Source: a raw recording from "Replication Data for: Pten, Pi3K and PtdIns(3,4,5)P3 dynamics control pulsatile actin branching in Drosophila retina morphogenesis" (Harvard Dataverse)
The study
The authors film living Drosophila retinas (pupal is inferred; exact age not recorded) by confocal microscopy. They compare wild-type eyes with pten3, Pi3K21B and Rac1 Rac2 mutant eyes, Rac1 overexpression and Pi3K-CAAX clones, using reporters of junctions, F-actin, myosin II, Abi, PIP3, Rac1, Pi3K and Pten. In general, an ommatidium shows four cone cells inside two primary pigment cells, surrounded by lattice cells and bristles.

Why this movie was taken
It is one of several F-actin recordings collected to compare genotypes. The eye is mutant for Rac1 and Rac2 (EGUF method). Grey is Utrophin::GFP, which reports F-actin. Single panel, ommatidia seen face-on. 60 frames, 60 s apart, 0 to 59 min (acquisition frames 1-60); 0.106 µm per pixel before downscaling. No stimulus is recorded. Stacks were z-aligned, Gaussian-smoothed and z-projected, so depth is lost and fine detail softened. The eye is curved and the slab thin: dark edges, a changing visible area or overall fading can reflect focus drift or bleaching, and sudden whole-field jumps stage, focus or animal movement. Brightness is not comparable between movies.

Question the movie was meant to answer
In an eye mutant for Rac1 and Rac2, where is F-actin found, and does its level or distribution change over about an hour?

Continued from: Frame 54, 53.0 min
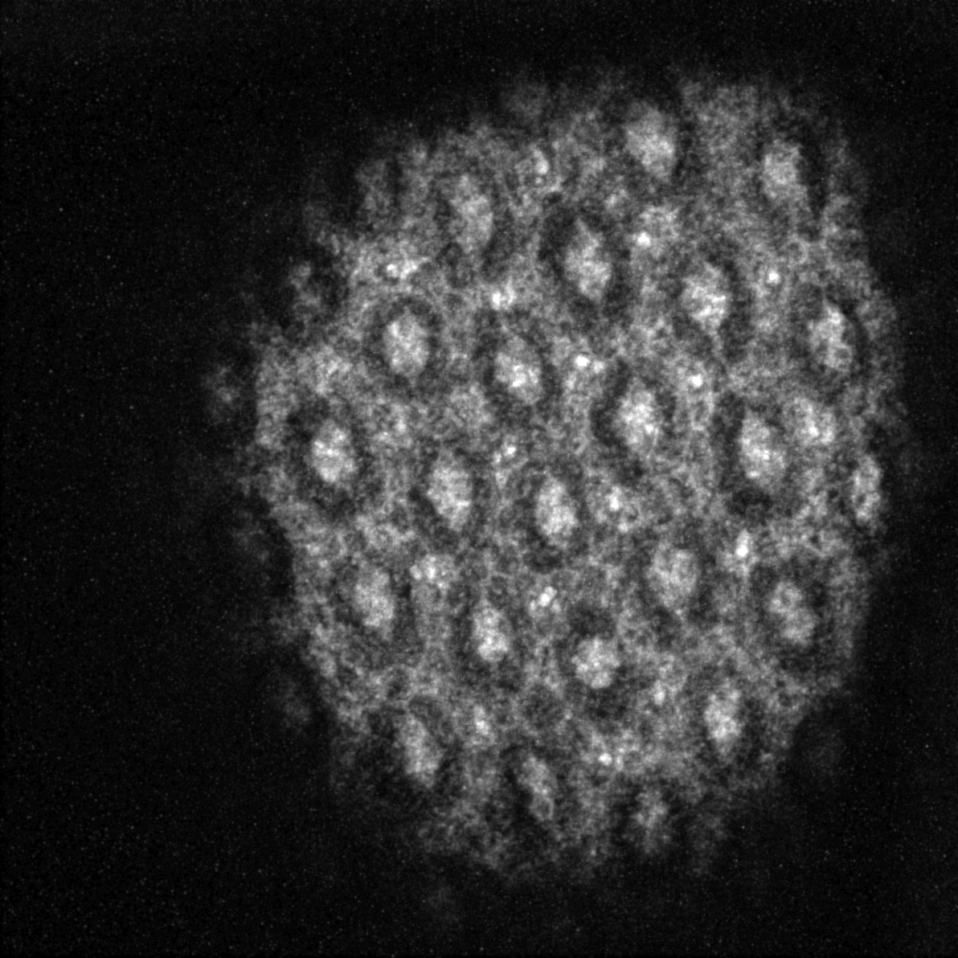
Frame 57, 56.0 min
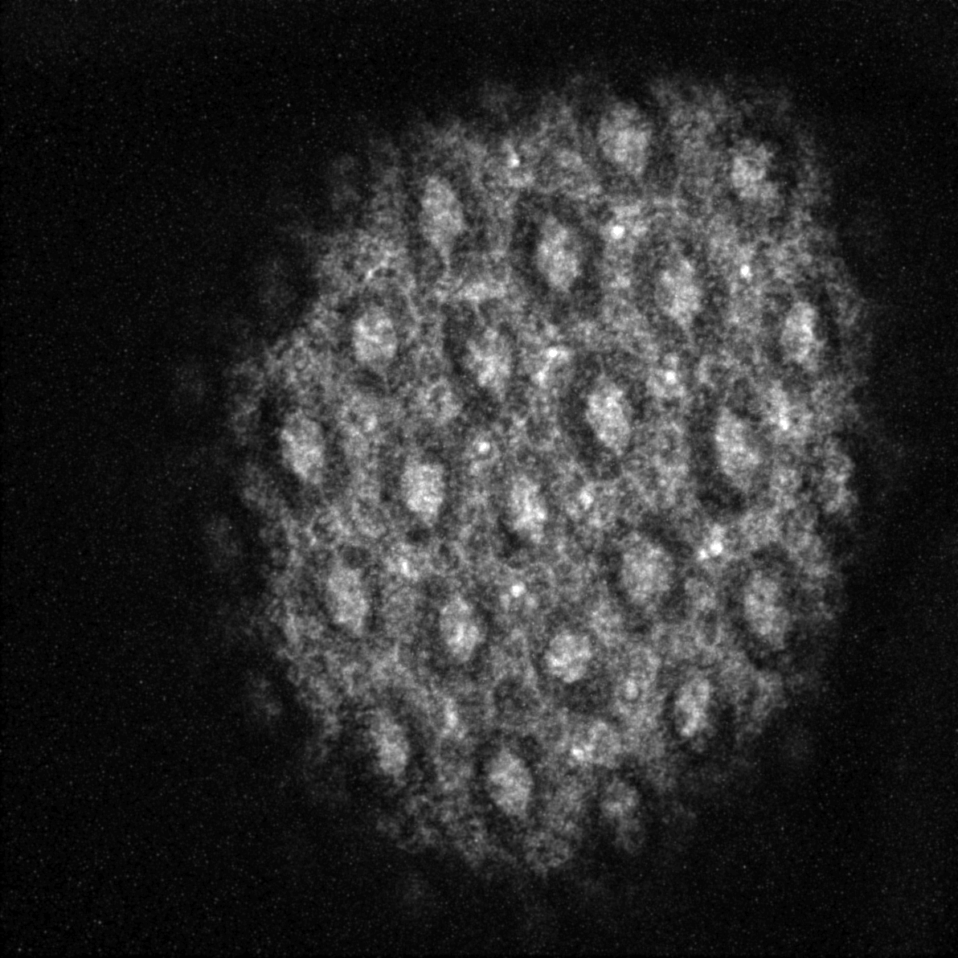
The retina keeps F-actin in rich cores, poor pigment-cell rings and an actin-filled lattice. Core and lattice signals both slip by about 6% as the visible area shrinks, which fits focus change or bleaching better than actin loss from one cell type. The sheet drifts sideways steadily, and units keep their neighbours. A lower-edge core that was narrow and dim at 53 min becomes broad with a clear dark surround by 56, while units at the left and right margins fade. These opposite changes suggest tilt, not cone-cell growth. The core that held the off-centre patch stays nearly even, so the patch has not returned.

Interommatidial actin remains site-specific. The long-lived prominent pair near the upper-left margin loses its compact spots at 54 min and is thin threads by 56, partly because that margin dims. The focus that condensed in the upper-left lattice at 52 to 53 min loosens back into a diffuse band by 56, so it lasted only a few minutes. In the central eye, one pair becomes a branched cluster from 54 min, while another condenses to a single focus. An elongated focus on the right gains a second point by 55 to 56. Local remodelling without Rac1 and Rac2 is plausible, though small depth shifts could contribute.

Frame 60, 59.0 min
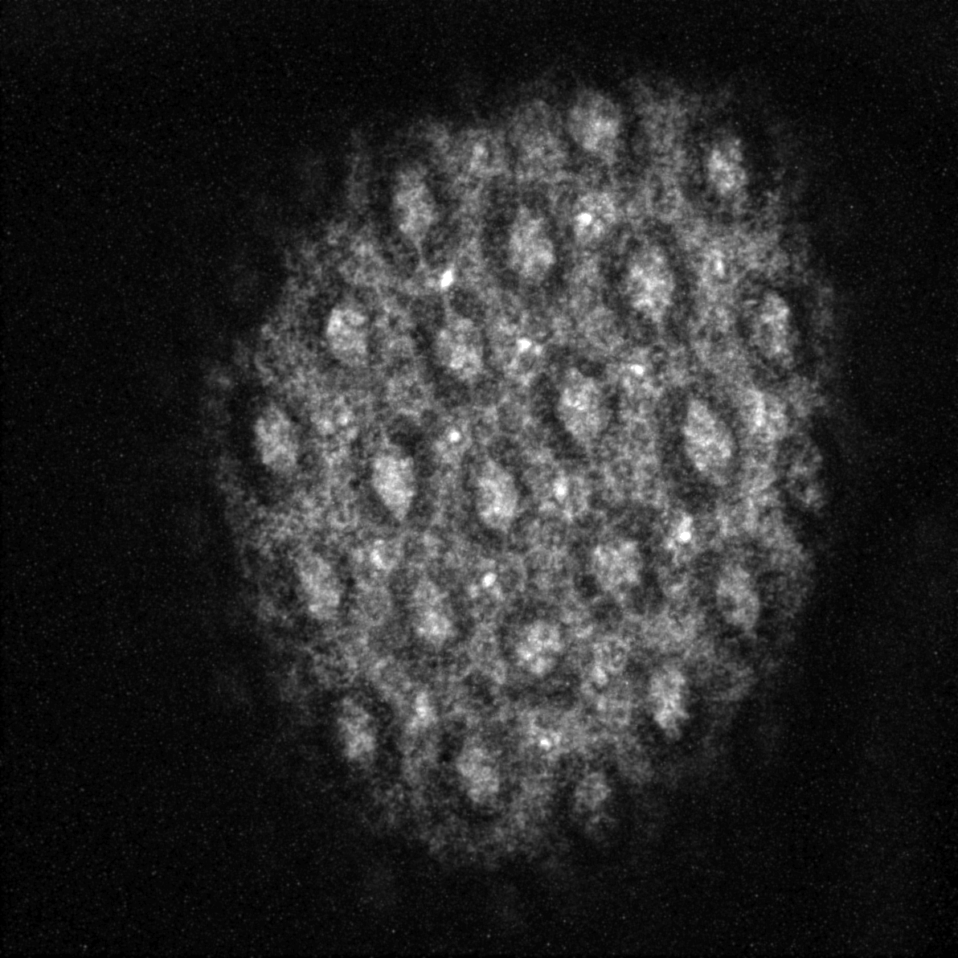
Interommatidial cells again gather actin at a place that held a focus a few minutes earlier, even without Rac1 and Rac2. In the band between an upper-left ommatidium and the next one below, diffuse at 56 min, a spot appears at 57, is compact at 58 and brightest and slightly elongated by 59. A focus had condensed close to this site at 52 to 53 min and then loosened, so this is probably a recurrence, not a first appearance. It sits near the end of the thin line from the upper core's lower pole, perhaps at a primary pigment-lattice vertex or bristle group. Neighbouring foci do not brighten to the same degree, one on the upper right fades, and the threads left by the prominent pair are gone from 57. Repeated local assembly or gathering is plausible, though a structure moving in and out of the slab remains possible.

The pigment ring around an upper-right core fills in while that around a lower-right core becomes patchy, again suggesting tilt. Units keep their neighbours through a shared drift.

Over the hour, this mutant eye keeps F-actin-rich cores, poor pigment zones and cortical and apical lattice actin. All these signals fade together late on, which suits bleaching or focus better than redistribution. Without wild type in this recording, normal levels or dynamics cannot be judged.

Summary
In this Rac1 Rac2 mutant retina, each ommatidium keeps an F-actin-rich core, probably the cone cells, within an F-actin-poor surround, probably two primary pigment cells. Lattice cells between units hold both cortical F-actin and a diffuse apical mesh. This organisation lasts the whole hour, and units keep their neighbours. Late on, all these signals fade together: central cores by about a quarter and lattice by about a sixth between 24 and 59 min.

Lattice outlines emerge at 6 to 12 min, give way to mesh at 12 to 13, return more weakly from about 26, clearest at 31 to 39, and soften at 40; later signs are slight. At both 12 to 13 and 39 to 40 min the visible area shrinks by a tenth or more within one minute, so changing depth explains these switches better than waves of assembly. At 49 min the sheet jumps almost rigidly back along its earlier drift, probably because the stage was recentred. Smaller changes are local: one core's off-centre patch fluctuates and is lost after 52 min, a long-lived pair of foci frays into threads at 54 to 56 min as its margin dims, and one focus condenses at 52 to 53 min, loosens by 56 and returns at 57 to 59.

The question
The movie answers this partly. It clearly locates F-actin in ommatidial cores, lattice borders and apical mesh, and interommatidial foci, with little in the pigment zones (0, 23, 35, 48 and 59 min). The layout persists throughout. Levels do change in the image: cores brighten over the first minutes, and everything dims late. But from 40 min the cores, lattice and pigment zones fade in nearly constant proportion, and one of two wild-type recordings from the same dataset also fades, so focus or bleaching is likelier than actin loss. Local foci do change, most clearly at 52 to 59 min. Those wild-type eyes show broader pigment rings, thin lattice rows and one bright focus at regularly spaced lattice corners, unlike this crowded lattice. Ages are not recorded and brightness is not comparable, and Mtl may remain active, so the difference cannot be assigned to Rac1 and Rac2 from these movies alone.

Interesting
1. Across the eye at 48 and 59 min, roughly six in ten to seven in ten units have an actin focus at the same relative position beside the core, more than random orientation predicts; about nine in ten do in a wild-type recording. Such repetition suggests bristle groups, which normally sit at every other lattice vertex (PMC10690107), and so partly retained planar pattern. I am moderately sure; a bristle-lineage marker would test it.

2. One upper-left interommatidial site brightens twice, at 52 to 53 and 57 to 59 min, while the upper-central focus barely changes at first. This suggests repeated local assembly or gathering of actin without Rac1 and Rac2. I have low to moderate confidence, because a structure could move in and out of the slab. Full stacks with a membrane marker would separate these; Arp2/3, formin or Mtl perturbation could then identify the source.

3. One core's off-centre patch lies to the same side for most of the time from about 2 to 49 min, with brief dips, dims at 50, returns weakly at 51 to 52 and does not recover by 59. Cone cells may differ in actin or turn it over within minutes, though a shallower slab or photoreceptors below could contribute. Confidence is low; depth-resolved imaging with junction and photoreceptor markers would test it.

